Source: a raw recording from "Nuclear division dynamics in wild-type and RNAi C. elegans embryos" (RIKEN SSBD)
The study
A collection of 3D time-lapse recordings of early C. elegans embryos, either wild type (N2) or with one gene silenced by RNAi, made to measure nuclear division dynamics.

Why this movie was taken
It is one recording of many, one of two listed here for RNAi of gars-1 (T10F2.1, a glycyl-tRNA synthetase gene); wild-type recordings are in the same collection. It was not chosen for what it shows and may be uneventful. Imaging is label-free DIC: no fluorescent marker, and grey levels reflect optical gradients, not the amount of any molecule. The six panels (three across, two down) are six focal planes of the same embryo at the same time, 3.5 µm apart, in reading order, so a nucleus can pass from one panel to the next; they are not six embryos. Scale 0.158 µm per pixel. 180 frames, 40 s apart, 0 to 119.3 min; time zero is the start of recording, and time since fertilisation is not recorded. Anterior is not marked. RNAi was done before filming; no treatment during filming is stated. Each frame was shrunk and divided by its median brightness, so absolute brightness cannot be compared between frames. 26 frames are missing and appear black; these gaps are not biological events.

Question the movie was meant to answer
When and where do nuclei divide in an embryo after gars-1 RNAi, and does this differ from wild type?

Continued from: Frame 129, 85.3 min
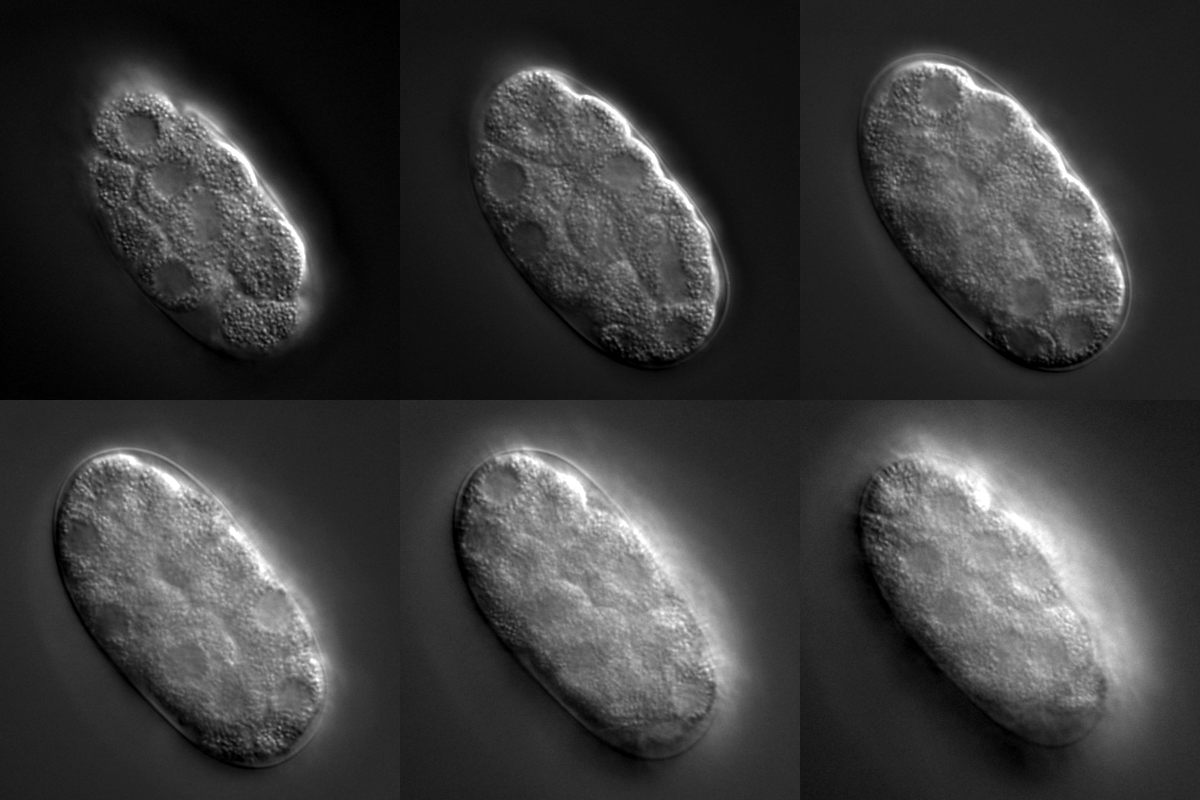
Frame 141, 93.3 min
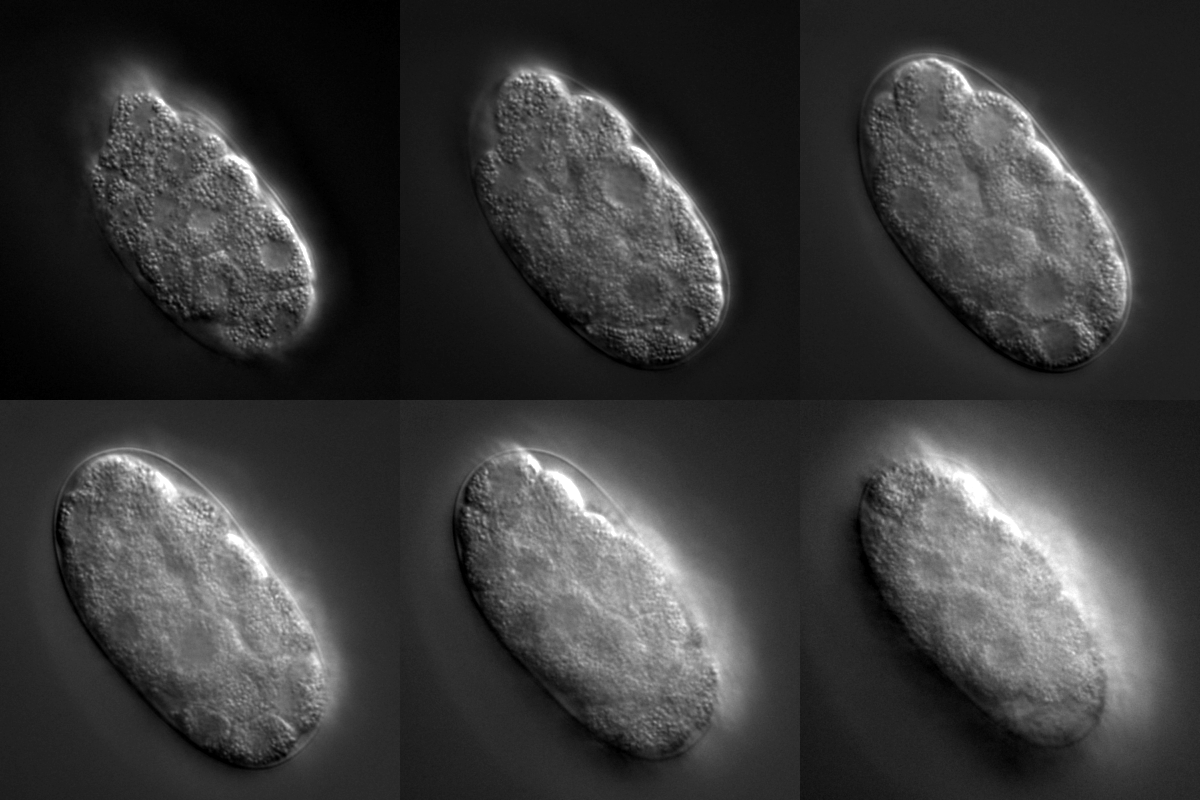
Ca and Cp have each divided roughly lengthwise, confirming that their long clear zones were spindles, and many anterior and ventral cells have now probably entered mitosis. A dorsal cleft splits Cp by 86.6 min while Ca is stretched along the axis, and a membrane crosses Ca's former spindle region by 88.0. Small nuclear areas re-form in all four daughters by 88.0, then round up as the cleft relaxes.

Large AB nuclei remain crisp to about 91.3 min but are mostly replaced by small or irregular clear areas at 93.3, while anterior notches deepen. This fits a new AB round, about 25 minutes after the last and longer than the 18–19 minutes before that; missing images hide the exact onset. In wild type the interval between divisions also lengthens with each generation in every founder lineage (PMC4309120), so slowing from gars-1 RNAi needs direct comparison.

The E daughters keep round nuclei, which now lie 4–5 µm further from the ventral side than at 73 min, fitting ingression as in wild-type gastrulation, although rolling could contribute. D and P4 at the posterior tip also keep nuclei, consistent with longer cycles.

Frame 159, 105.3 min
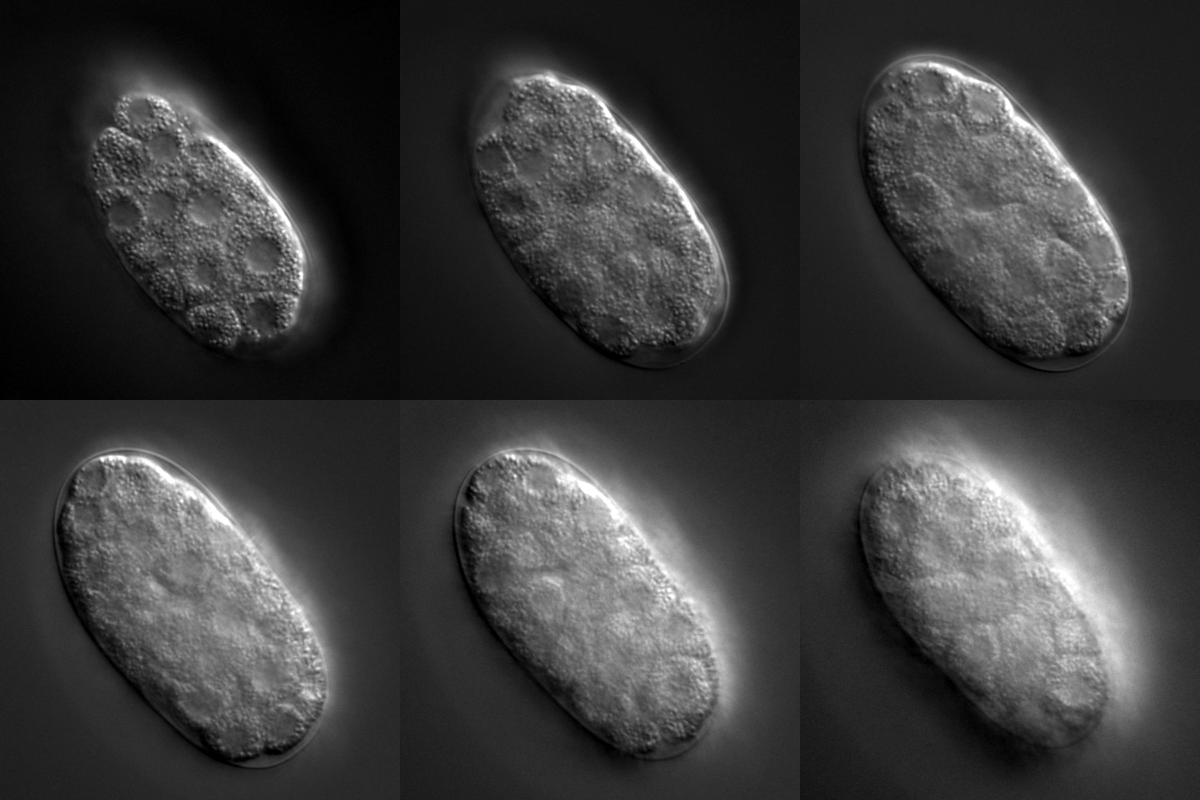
The anterior and upper cells, mostly AB-derived, have completed their mitoses and returned to interphase. By 97.3 min small nuclei are re-forming in several of them, and by 105.3 about eight crisp, round nuclei lie in smaller cells of the uppermost plane. If this was a full AB round, the lineage now has about 32 cells, though I cannot count them all. The anterior and dorsal notches smooth out as mitotic rounding relaxes, so the cells still complete cleavage and rebuild nuclei after gars-1 RNAi.

The slower posterior lineages are now dividing. The anterior E daughter's large interior nucleus is round to 98.0 min and gone by about 100; the posterior one's goes between 101.3 and 102.6, leaving irregular clear areas and curved membranes. Both have therefore probably entered mitosis, 42–45 minutes after E, a long cycle that fits the gap phase first added in wild-type E daughters (PMC4309120); their furrows are not resolved. D's nucleus at the posterior tip is crisp to 101.3 min and lost by 102.6. Smaller clear areas then appear above and below it, in planes about 7 µm apart, and by 105.3 rounded cells lie at both depths, so D has probably divided, about 35 minutes after P3 broke down. P4 and the four C granddaughters keep their nuclei.

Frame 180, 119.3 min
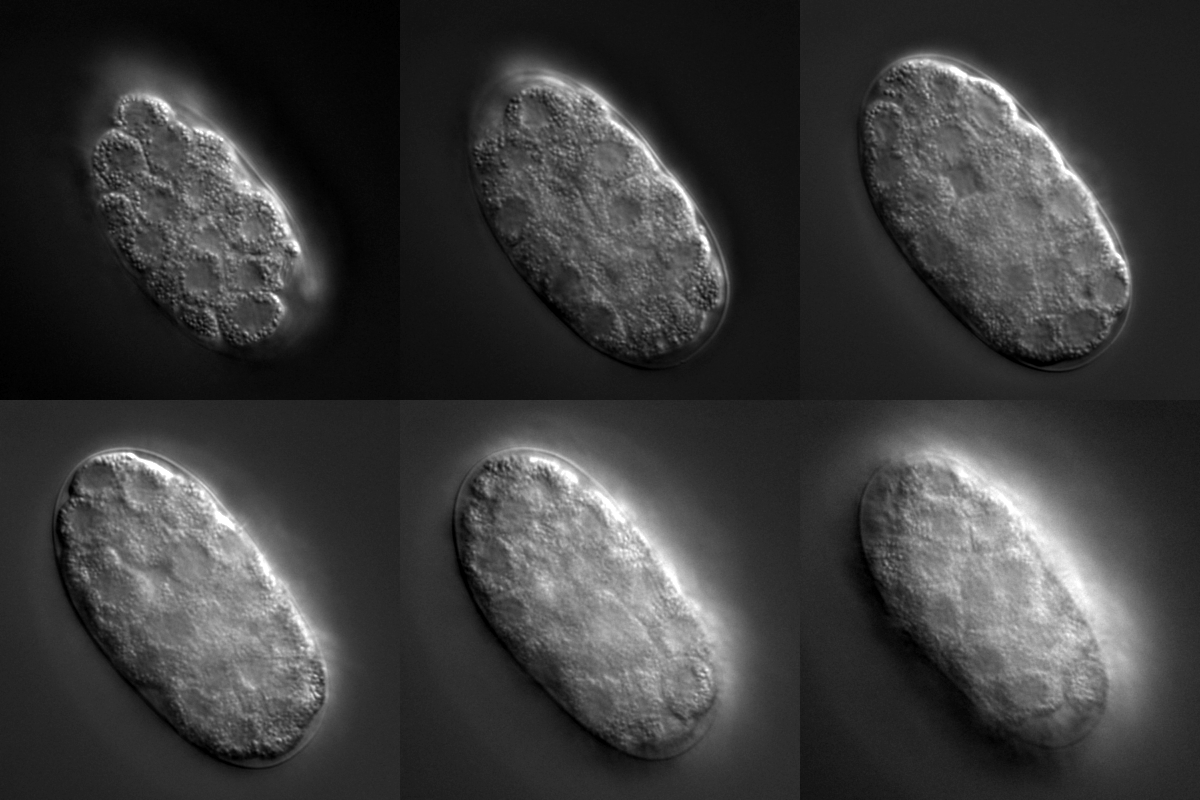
Two C-lineage cells have divided together while most upper cells finish interphase. Their large nuclei, one posterior-dorsal and one central, stay crisp through 112.0 min, lengthen by 114.6 and are lost by about 116. By 117.3 a membrane crosses the posterior-dorsal cell, and at 119.3 two smaller nuclear areas lie on either side of a dorsal notch, fitting daughters rebuilding their nuclei; small areas also replace the central nucleus. Tracked from 88.0 min, these are the anterior daughters of Cp and Ca, so their cycle lasted about 31 minutes, longer than the 24 before, as later wild-type cycles also lengthen. Their posterior sisters, including the nucleated cell at the posterior tip, keep intact nuclei. The C lineage has thus become asynchronous along the lines of fate: in wild type the anterior pair make mainly skin and the posterior pair muscle.

The yolk-rich cell at the tip regains a small nucleus between 106.6 and 109.3 min, which supports the view that it is a D daughter returning to interphase.

AB-derived nuclei enlarge and sharpen to about 117.3 min, then several soften at 119.3, so another round may be starting, though no spindle is clear.

The recording ends with cells still dividing and lineage order broadly wild-type-like. It shows no arrest after gars-1 RNAi; subtle slowing needs matched controls, and knockdown strength is unknown.

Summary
The early *C. elegans* embryo divides quickly using maternal supplies plus some new protein, while PAR polarity makes its lineages differ in size, spindle axis and timing. After gars-1 RNAi, the zygote still did this. Its joined pronuclei (0.0 min) lost their outlines by 2.7 min, and cleavage gave a larger AB and a smaller P1. AB lost its nuclear envelope near 17.3 min and P1 about two minutes later, giving four cells by 23.3 min. ABa and ABp broke down near 33 min, then EMS (36–37) and P2 (about 39.5), reaching about eight cells by 43 min. Later rounds kept this order: AB cells near 48 min, MS near 54.5, E near 56.5, C near 60, AB again near 67 and P3 near 66–67. The MS daughters probably divided near 76, Ca and Cp broke down near 84, and a largely AB round began around 92. The E daughters followed near 99 and 102, D probably near 102, and two C granddaughters near 115. Between mitoses, cells rebuilt nuclei, flattened and repacked, and the E daughters' nuclei moved inward. Division was continuing at 119.3 min.

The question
The movie partly answers it. Divisions can be timed and placed well to about eight cells (0–43 min), and for followed C, E, MS and D cells afterwards, but many AB cells overlap, spindles run steeply in depth and frames are missing. AB-lineage breakdowns came roughly 15–16, 15–16, 15–17, 19 and 25 minutes apart. P1 divided lengthwise (22.0–23.3 min), AB daughters roughly left–right (34.7–37.3), and EMS (38.0–40.7), MS (55.3–57.3) and C (61.3–65.3) lengthwise. Judged the same way, AB to AB-daughter breakdown took about 15.5 minutes here, about 17 in the second gars-1 recording and about 14.5–15.5 in three wild-type recordings. So there is no arrest or gross change in order or axis, and any slowing in this embryo is within a frame or two of wild type at that stage. More embryos are needed, with known temperature, because cycle rate in early embryos changes about 2.8-fold per 10 °C (PMC12394406), and with known knockdown strength.

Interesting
1. The lag from AB-lineage to P-lineage breakdown grew from about two minutes (AB–P1) to roughly six or seven (AB daughters–P2). Inherited cell-cycle regulators or cell size could set this. I am confident in the widening, not its cause. Compare controls and par mutants, with labelled PLK-1 or CDC-25.

2. Shell space at the anterior end was nearly filled at 21–27 min, had reopened by 31.3 and was wide by 34.7, as the AB daughters rounded up. Mitotic rounding may reshape the whole embryo and shift contacts. The timing is moderately convincing; rolling could contribute. Image membranes in full 3D, and weaken cortical actomyosin.

3. AB daughters divided with a skew (36.7–37.3 min), and cells repacked together by 46.0–50.0. This could be the chiral cortical flow that skews wild-type ABa and ABp (PMC7394549). I am unsure, because handedness was not established and rolling is possible. Track labelled nuclei and myosin in several embryos.

